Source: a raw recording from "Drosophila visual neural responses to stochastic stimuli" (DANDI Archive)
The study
The authors change ion channel expression in single cell types of the fruit fly motion-detection circuit and ask how the timing of excitatory and inhibitory inputs sets the speed tuning of the direction-selective neurons T4 (light edges) and T5 (dark edges). Mi1 is one of the excitatory inputs to T4.

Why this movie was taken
It is one of many recordings comparing manipulated flies with genetic controls, and was not chosen for what it shows. A living female carries RNAi against the potassium channel slowpoke in Mi1. T4 and T5 in the optic lobe express GCaMP6f (brighter when calcium rises), imaged by two-photon at 930 nm. Left: fluorescence, fixed contrast. Right: dF/F against each pixel's 25th percentile in this clip, black -44.2% to white +668.3%. The clip is raw frames 1-780 of 12762, four averaged per frame (about 0.31 s each at the stated 13 Hz; the series header says 3 Hz, taken as an error), 0 to 59.69 s. Frames were smoothed and appear already motion-corrected, so black margins or jumps may occur. Stripes or uniform flicker are probably stray stimulus light. Visual stimuli were used in the session, but those in this clip are not stored. Scale is unknown.

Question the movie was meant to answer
Where and when does calcium change in T4 and T5 neurons of this fly during the session?

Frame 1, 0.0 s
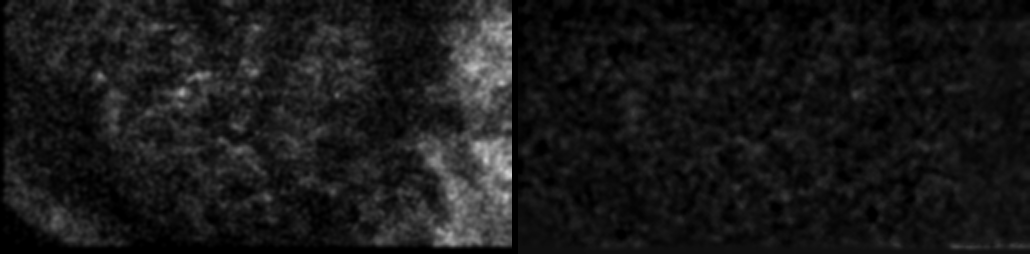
T4 and T5 neurons are at or near resting calcium as the clip opens: dF/F is close to baseline throughout, with only fine mottling that looks like photon noise. These cells are the fly's first strongly direction-selective neurons. From other work, T4 dendrites in the medulla compare cholinergic excitation from Mi1 and Tm3 with differently timed inputs, including GABAergic and glutamatergic inhibition from neighbouring points in visual space. T5 does the equivalent for dark edges in the lobula. Both send axons to four lobula plate layers, one per preferred direction.

Slowpoke is a calcium-activated potassium channel that helps repolarise neurons. Knocking it down in Mi1 should alter the time course of T4's excitation, and so its speed tuning, while T5, which does not rely on Mi1, offers a useful comparison. GCaMP6f sits in T4 and T5, so any Mi1 effect is read only downstream.

The dim, grainy central tissue with a few brighter strands is probably neuropil filled with fine T4/T5 processes. The much brighter tissue along one side shows little dF/F, so its brightness probably reflects dense labelling or high resting fluorescence rather than a response. Layers and single cells cannot be assigned from this frame.

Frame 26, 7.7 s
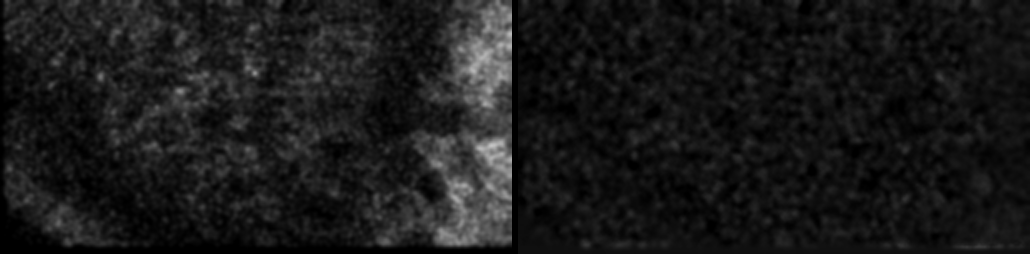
T4 and T5 stay near resting calcium for these first 7.7 s: dF/F shows only shifting grain, and no patch of neuropil brightens and holds from one sampled moment to the next. The brighter strands in the central neuropil vary in sharpness without a trend, and the densely fluorescent tissue along the side keeps its pattern. Two isolated specks, near 3.7 and 5.2 s, are each seen at only one sampled moment and are too small to read as a neurite responding, so they are probably detector noise.

In other work, T4 and T5 are quiet at rest and their calcium rises steeply when an edge moves in the preferred direction. The simplest guess is that no effective motion is reaching these cells yet, though the stimulus is unknown. Slowpoke knockdown in Mi1 is not accompanied by obvious ongoing T4 activity here, but the wide dF/F scale could hide small changes, and resting calcium says little about response timing.

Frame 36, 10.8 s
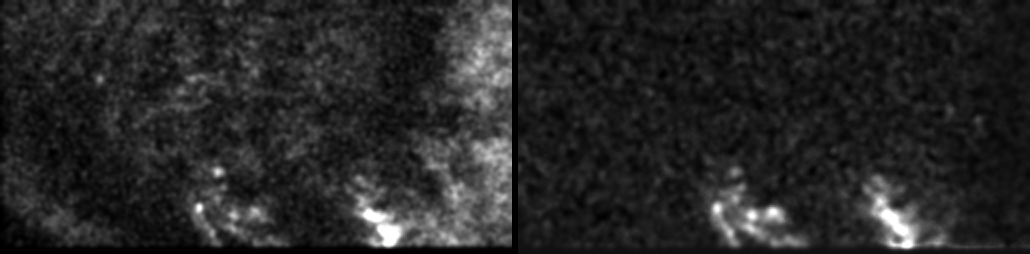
A restricted group of T4/T5 processes has now fired a strong calcium response, the first clear one in the clip. It begins as a small spot at the field's border, beside the densely labelled tissue. The spot appears by 9.2 s and is still there, weaker, at 10.2 s. By 10.8 s that site has grown into a branching streak, and a second branched, beaded cluster has lit up farther into the neuropil. Both rise within about 0.6 s, with dF/F in the hundreds of percent.

From about 8 s the whole field also brightens slowly, and dim tissue gains about as much absolute signal as bright tissue. That is probably stray light from a brightening stimulus screen, not calcium. It suggests that a bright edge is entering the fly's view, which would favour T4, although nothing here identifies the cell type. The densely labelled tissue holds its place, so movement does not explain the local rise.

T4/T5 are retinotopic, so local activity probably means that motion reached a small part of visual space. The two clusters may be separate cell groups, or different compartments of related cells.

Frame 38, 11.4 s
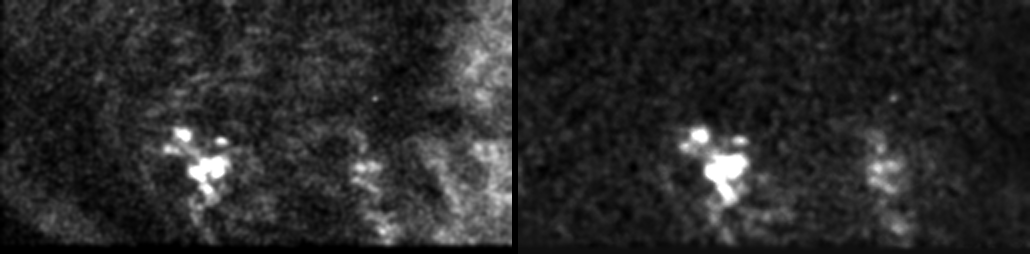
The calcium response is now travelling through the T4/T5 neuropil, with new processes recruited farther in from the field's border as those active first recover. In the deeper cluster, the curved, beaded processes near the border give way by 11.1 s to a compact, intense group just beyond them, and by 11.4 s separate spots light up farther in still. The cluster near the densely labelled tissue also extends inward at 11.1 s, but is fading throughout by 11.4 s. The surrounding tissue holds its place, so movement does not explain the advance.

Because the early sites dim within about 0.3–0.6 s while new ones rise, this is more likely successive retinotopic neighbours responding to a moving edge than calcium spreading along one neurite. The two clusters advancing the same way suggests two compartments or layers mapping the same motion, though T4 and T5 still cannot be separated. Without the stimulus speed, the timing says nothing yet about slowpoke loss in Mi1.

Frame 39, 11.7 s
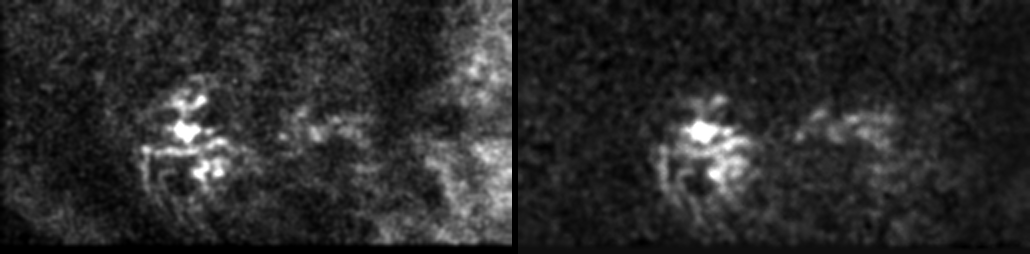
The wave of T4/T5 activity keeps moving inward, and calcium now also shows in thin processes alongside the terminal-like or dendrite-like clusters. In the deeper cluster, the compact group that dominated at 11.4 s has faded to a smaller bright knot and a faint loop, while the spot just beyond it has grown into the strongest site, with weaker branches lighting up farther in. The cluster nearer the densely labelled tissue has lost its earlier sites, and a fainter band of processes is active farther in, again keeping step with its partner.

New here are a fine neurite crossing the deeper cluster and several slender, roughly parallel fibres curving back toward the field's border. They are probably neurites linking T4/T5 arbors, perhaps axons, filled with calcium as their cells depolarise. Some signal may therefore travel within cells, so the earlier account of successive retinotopic neighbours remains likelier for the advance but may not be the whole story.

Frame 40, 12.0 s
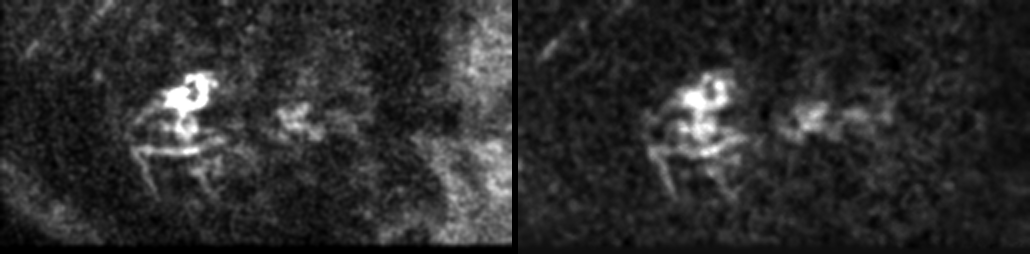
The T4/T5 response moves another step inward. In the deeper cluster, the strongest site of 11.7 s has shrunk to a weaker knot, the older knot nearer the border has nearly gone, and the branches just beyond have become the brightest, forming an intense mass joined to a beaded loop. Arbors lighting and dimming within a few tenths of a second still best fit neighbouring cells being driven in sequence, probably by a moving edge.

The partner cluster now departs from that pattern: its activity concentrates in a compact group on the side facing the deeper cluster, while the part nearer the densely labelled tissue fades. That shift is more sideways than inward, so the two maps may not be simply parallel.

The crossing neurite stays active and now appears to bend into a slender fibre toward the border, consistent with a connecting process, though its cell is unresolved. Faint oblique strands far from both clusters could be weak activity or a small focus shift.

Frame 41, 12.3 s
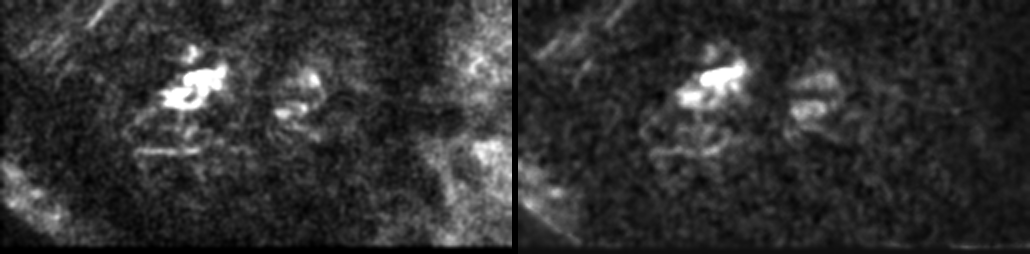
The T4/T5 response takes another step inward. In the deeper cluster, strongest activity has passed to the site of the beaded loop, now a solid, intense streak. The mass that led at 12.0 s is weaker, the older knot nearer the border has nearly faded, and a small spot is active beyond the streak. This continued hand-off still favours neighbouring cells driven in sequence, probably by a moving edge.

The partner cluster again advances the same way, its compact group giving way to two bands, one clearly farther in. The sideways shift at 12.0 s therefore looks temporary, and two maps of the same motion become likelier again.

The crossing neurite dims and the slender fibres toward the border disappear, as expected if their calcium is clearing. A rim of tissue across the dark gap from the deeper cluster now lights up abruptly, almost tripling its fluorescence since 11.7 s, and the oblique strands rise with it. The densely labelled tissue keeps its place and texture, so a focus shift is a poor explanation. The rim is probably another T4/T5 neuropil, perhaps dendrites in the medulla or lobula, with the strands as fibres serving it.

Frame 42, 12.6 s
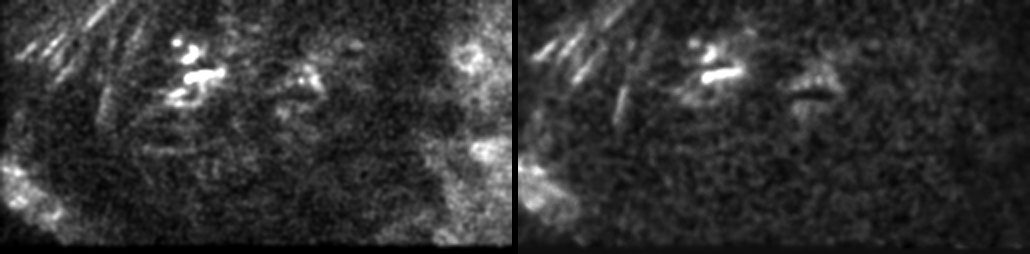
The T4/T5 response is still moving inward, and it now peaks in tissue outside the two clusters as well. In the deeper cluster, the small spot just beyond the streak at 12.3 s has become an intense curved knot, with a separate round spot active farther in, while the mass nearer the border has largely faded. The streak itself stays strong but narrower, so this site has not yet handed off completely. Recruitment ahead and decay behind still favour neighbouring cells driven in turn, probably by a moving edge. The partner cluster weakens only modestly and also moves farther in.

The rim across the dark gap reaches its strongest signal, more than three times its level at 11.7 s, and the parallel oblique strands brighten sharply. The densely labelled tissue hardly moves, so these are probably calcium responses rather than tissue coming into focus. One edge would be expected to excite T4/T5 dendrites, linking fibres and axon terminals at nearly the same time, because each map represents the same point in visual space. Which neuropil forms the rim is not resolved. Fading of the crossing neurite fits calcium clearance, but without a control in the same frame its rate says nothing about slowpoke loss in Mi1.

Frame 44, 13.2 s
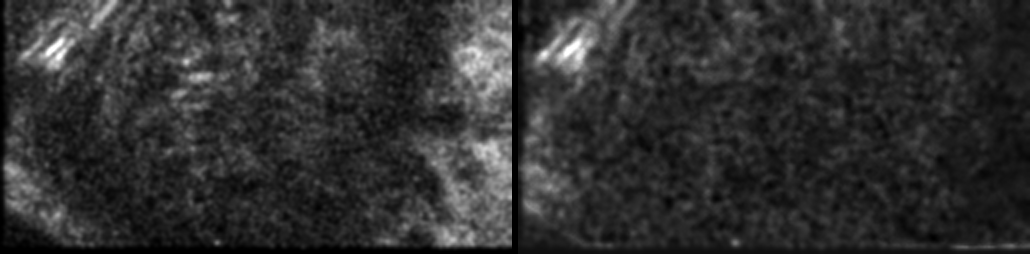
The T4/T5 response leaves the clusters over this interval as its wave reaches the far edge of the field. At 12.9 s the streak and curved knot in the deeper cluster are weaker, while a small pair of spots appears farther along the same path, and the partner has also moved close to the far edge. By 13.2 s only traces remain in both. The edge probably crossed the part of visual space sampled here and moved beyond it, so excitation ceases and calcium is cleared.

The oblique strands are now the strongest signal, with dF/F above 600% at 12.9–13.2 s, while the rim across the dark gap is already falling from its 12.6 s peak. Rim and strands therefore rise and fall in order, one slightly after the other, as expected if the edge reaches the visual positions they represent at different times. A general focus change would not easily give this order, and the densely labelled tissue stays in place. The strands are probably bundles of T4/T5 fibres. The stray-light background remains raised across the field, so faint dF/F everywhere is not residual calcium.

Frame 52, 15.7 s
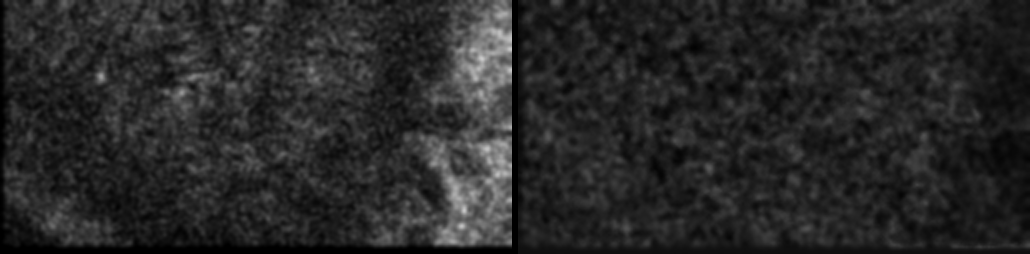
T4/T5 calcium has fallen back in every responding structure, and the neuropil stays quiet through 15.7 s. The oblique strands, the last to respond, weaken by 13.5 s, are barely visible at 14.2 s and are gone by 14.5 s, and the rim across the dark gap dims over the same period. This smooth loss over 1–2 s, with the densely labelled tissue staying in place, looks like calcium being cleared from fibres and neuropil rather than tissue drifting out of focus.

A slight, even brightening remains across the whole field. It raises dim and bright tissue by about the same absolute amount, so it is probably light from a screen that stayed bright after the edge passed. T4/T5 are therefore quiet under steady light, which fits cells that respond to motion rather than to brightness itself. Calcium recovers with slowpoke knocked down in Mi1, but this says nothing about response speed without a comparison.

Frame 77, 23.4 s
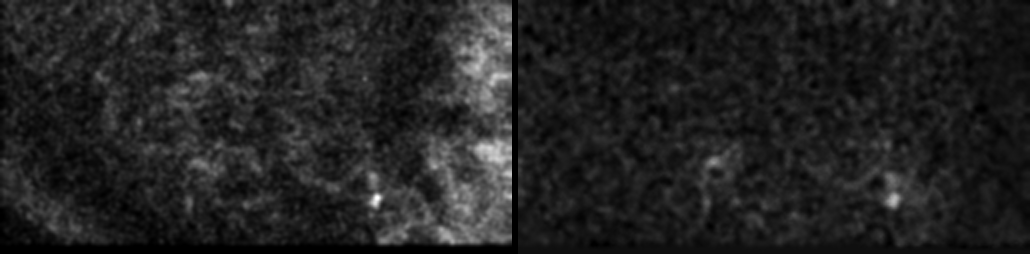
T4/T5 processes begin a second calcium response after a long quiet stretch. The neuropil stays near rest through 22.2 s. A small spot lights up at the border beside the densely labelled tissue at 22.5 s, and by 22.8 s a second, deeper site is active at the same border, where the first response also began. By 23.1–23.4 s both have moved inward: a compact spot with a fainter one next to it beside the dense tissue, and a weaker patch with a thin process deeper in the neuropil. A fine fibre across the dark gap is briefly visible at 22.8–23.1 s. The pair of advancing sites repeats the first response, but more weakly.

The stray-light background is now falling, whereas it was rising during the first response. A dark edge following the same path as the earlier bright one would explain both, and would make T5 the likelier source this time, since T4 answers bright and T5 dark moving edges (PMC5582866). Other flies of this dataset, including one with the Mi1 driver but no manipulation, respond at about this moment too, so a spontaneous event is unlikely. The weaker response cannot be put down to slowpoke loss in Mi1, which should act mainly on T4.

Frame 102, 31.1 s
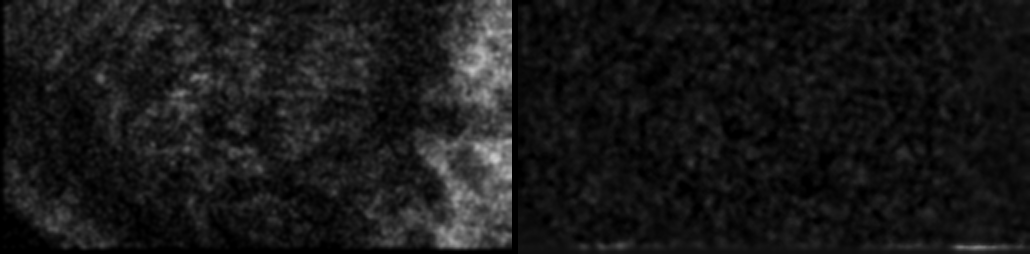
The second T4/T5 response continues inward and is then over by 24.6 s. By 23.7–24.0 s a compact arbor group is strongly active in the deeper neuropil, with dF/F close to 480%, and a slanting band is active in the partner region nearer the densely labelled tissue. Both lie well inward of their 23.4 s sites, which have faded, so neighbouring cells are again handing off along two parallel paths. At 24.3 s both are diffuse, and a few faint spots near the far border at 24.9–25.5 s may be the last trace of the sweep. The tissue stays almost still.

The response follows the same route as the first but is smaller and more patchy, and the rim across the dark gap and the oblique strands do not visibly join in. The stray-light background falls to its dark level by about 26 s, which fits a dark edge having cleared the screen. T5 is then the probable responder, with weaker drive or fewer cells in this plane explaining the smaller signal.

From 26 to 31.1 s the neuropil is quiet. A slight sharpening of the oblique strands near 27–28.6 s barely exceeds the grain and could be weak activity or small drift.

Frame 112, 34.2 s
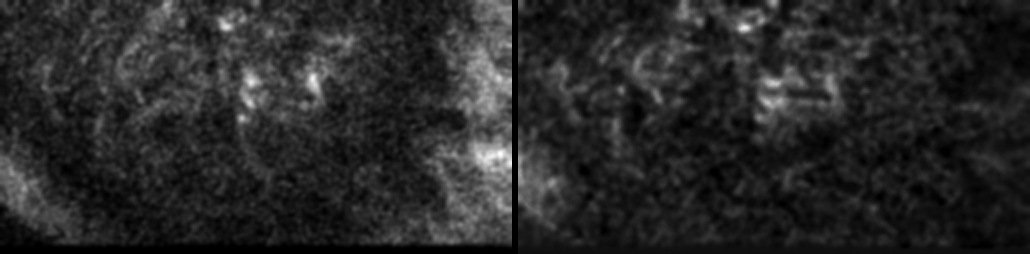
A third calcium response begins in T4/T5, and this one starts at the opposite side of the field. Fine fibres along the neuropil's edge brighten at 32.3 s and the oblique strands rise from 32.6 s, reaching dF/F near 500% at 33.2 s. By 33.5 s a compact spot and a nearby band are strongly active at the far border, where the first response ended. By 34.2 s two groups of processes have lit up nearer the middle of the neuropil, one with a slender neurite trailing from it, while the spot at the far border persists. Activity is therefore travelling toward the border where the first two responses began, probably because motion now crosses the fly's view in the reverse direction.

The strands peak before the rim across the dark gap, which is still climbing at 34.2 s. In the first response the rim peaked first. This reversed order fits both structures responding retinotopically to the edge and argues against focus as the cause. Small jumps of the tissue do occur at 33.5 and 34.2 s, but they are much smaller than the advance. The stray-light background rises again from about 32.5 s, so a bright edge, and T4, are the likelier source.

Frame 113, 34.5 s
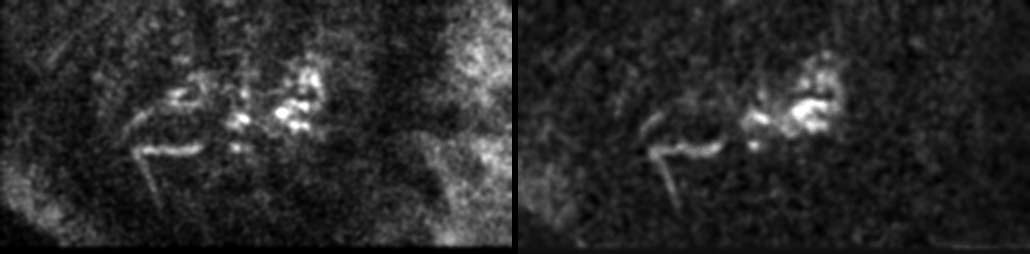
T4/T5 processes are now strongly driven, and the third response moves on toward the border where the first two began. The group nearer the densely labelled tissue becomes an intense branched mass just beyond its earlier site, with weaker activity persisting behind, while its deeper partner becomes a compact knot and a separate spot, also displaced toward that border. Both groups lie between the two paths used by the first response, so reversed motion is activating different arbors. T4 and T5 subtypes with different preferred directions end in separate lobula plate layers (PMC5582866), and a switch between layers would explain this side-step.

A thin process beyond the deeper group has also lit up, running away from it and then bending sharply into a finer branch. It lies where the crossing neurite was active around 12.0 s, so fibres serving cells of different preference probably run together here. It is probably a T4/T5 axon filling with calcium as its cell depolarises. The oblique strands dim as it brightens, while the rim across the dark gap is at its peak for this response, consistent with the edge passing successive visual positions.

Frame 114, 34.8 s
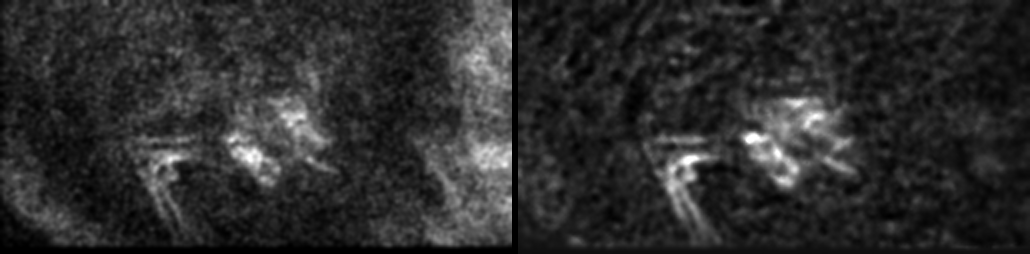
T4/T5 cells remain strongly active, and calcium now fills several linking neurites as well as the arbors. The deeper group's knot and separate spot give way to a looped, beaded cluster, while the mass nearer the densely labelled tissue becomes weaker and more diffuse with fine branches. Activity as a whole has shifted another step toward the border where the first response began. The tissue also jumps slightly in this frame, but by far less than the activity advances, so continued motion across visual space remains the best explanation.

Where one bent process was clear at 34.5 s, there are now roughly parallel strands turning together, with a bright loop at the bend. They may be a bundle of T4/T5 fibres from neighbouring cells recruited together, and their strongest part has shifted toward the same border as the arbors. Movement during frame averaging could duplicate a single fibre, so the number of active cells is uncertain. The rim across the dark gap fades while the strands stay bright, which favours real calcium in the fibres.

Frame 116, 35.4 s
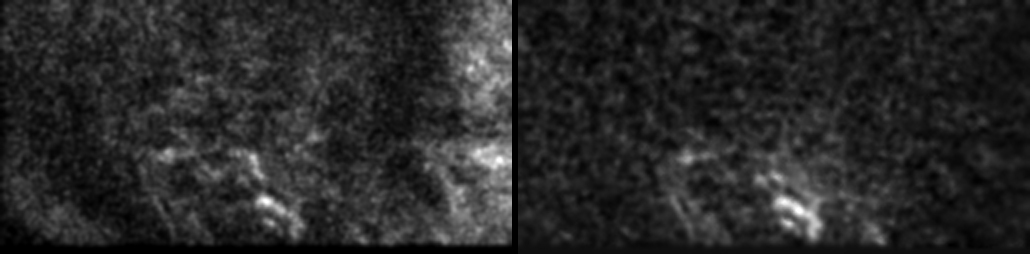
The T4/T5 sweep carries on toward the border where the first response began, keeping the direction it has had since 33.5 s. At 35.1 s the looped cluster breaks into beads, with a compact knot and a separate spot on its leading side. By 35.4 s the strongest calcium lies in a curved streak close to that border, while the beads behind fade. The partner group becomes diffuse and then nearly disappears, although a faint patch at the border nearer the dense tissue is probably its counterpart arriving there.

Together with the preceding steps, this is one continuous crossing of the field, opposite to the first two. Cells preferring the opposite direction are the likely responders, since T4/T5 respond poorly to motion against their preferred direction. The small jumps of the tissue here are far too slight to produce the advance.

The bent fibres dim sharply, probably as calcium clears, but persist faintly, so they have not simply left focus.

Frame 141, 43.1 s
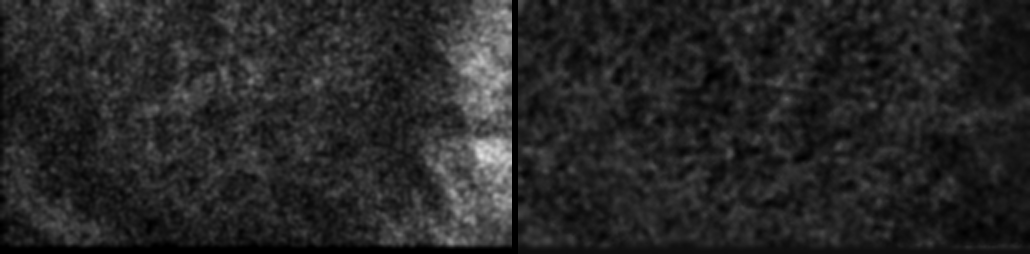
The third T4/T5 response ends at the border it was heading for. At 35.7 s the curved streak is fading and a row of spots at the border beside the dense tissue, its partner, is still active. By 36.3 s both have fallen to near-resting calcium. An edge leaving the sampled visual space would explain this ending.

Brightness then appears on the far side of the neuropil, where this sweep had begun. It starts as a small streak and spot at 36.6 s, is strongest at 37.2 s with dF/F above 600% at one site on the far border, and weakens to near the grain by about 40 s. A faint curved line also runs along the earlier fibre bundle at 37.8–38.2 s. These sites stay put rather than advancing, so they are not another sweep. The densely labelled tissue broadly keeps its pattern, so late activity in other T4/T5 processes is plausible, although the tissue jumps slightly in some of these frames and the cause is not settled.

The neuropil is then quiet to 43.1 s, while the stray-light background stays high. Cells again fall silent under steady light, and calcium recovers with slowpoke knocked down in Mi1.

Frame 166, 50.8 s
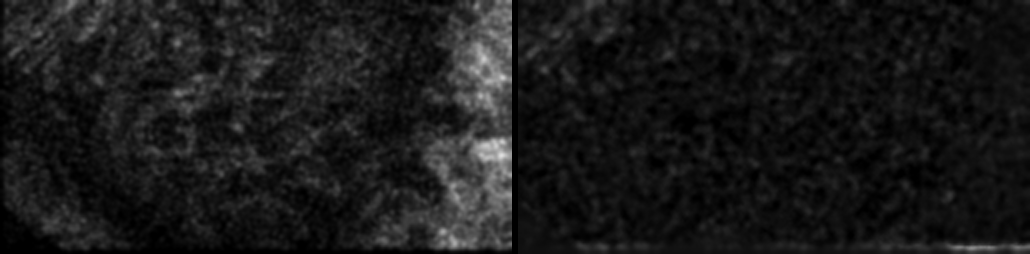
A fourth, weaker calcium response sweeps across the T4/T5 neuropil in the same direction as the third. A compact spot lights up near the far border at 45.8 s. By 46.5–46.8 s activity has moved to mid-neuropil, where a small branching knot is joined to a long, straight process that runs away from the densely labelled tissue and then bends sharply, much like the bent process of 34.5 s. At 47.4–47.7 s several bright knots lie close to the border where the first response began, and by 48.3 s they have faded. The sweep takes about 2 s and advances far more than the tissue moves.

The stray-light background falls during this response and reaches its dark level by about 50 s. The second response was also weak and accompanied by falling light, so a dark edge exciting mainly T5 is the probable cause of both. The rim across the dark gap stays quiet again, as it did then.

A thin oblique fibre is active at 47.7–48.0 s and still faintly visible at 48.3 s, as if its calcium were clearing. The oblique strands brighten only faintly at 49.5–50.8 s, with no response in the clusters, so weak activity and drift both remain possible.

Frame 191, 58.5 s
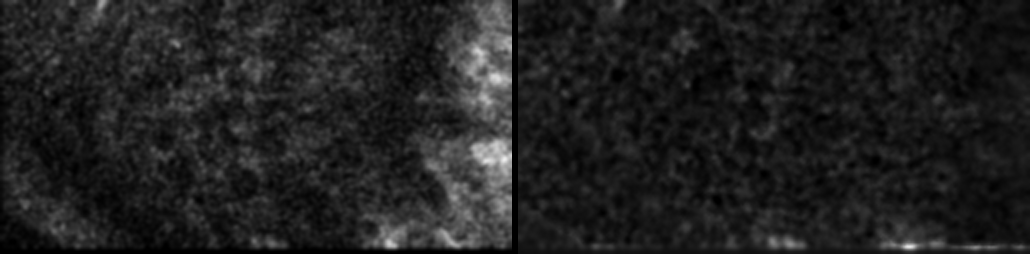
T4 and T5 stay near resting calcium for most of this interval, then processes at the field's border may be starting a fifth response. No neuropil site brightens and holds through 56.0 s. A faint spot appears beside the densely labelled tissue at 57.2 s, and by 58.5 s two border sites are active, a stronger one next to that tissue and a weaker one deeper in the neuropil. The first and second responses also began as a pair at this border, so motion is probably entering the same part of visual space in the same direction. However, these sites lie along the motion-correction margin, where tissue shifting into view could mimic activity, and no inward advance is visible yet.

The stray-light background starts to rise again at about 56 s, as it did shortly before the first response, which suggests another bright edge. Faint curved fibres at 56.0 s and the oblique strands at 57.2 s barely exceed the grain, and weak activity cannot be told from drift. The long quiet before this shows no sustained calcium rise with slowpoke knocked down in Mi1, but cannot reveal altered timing.

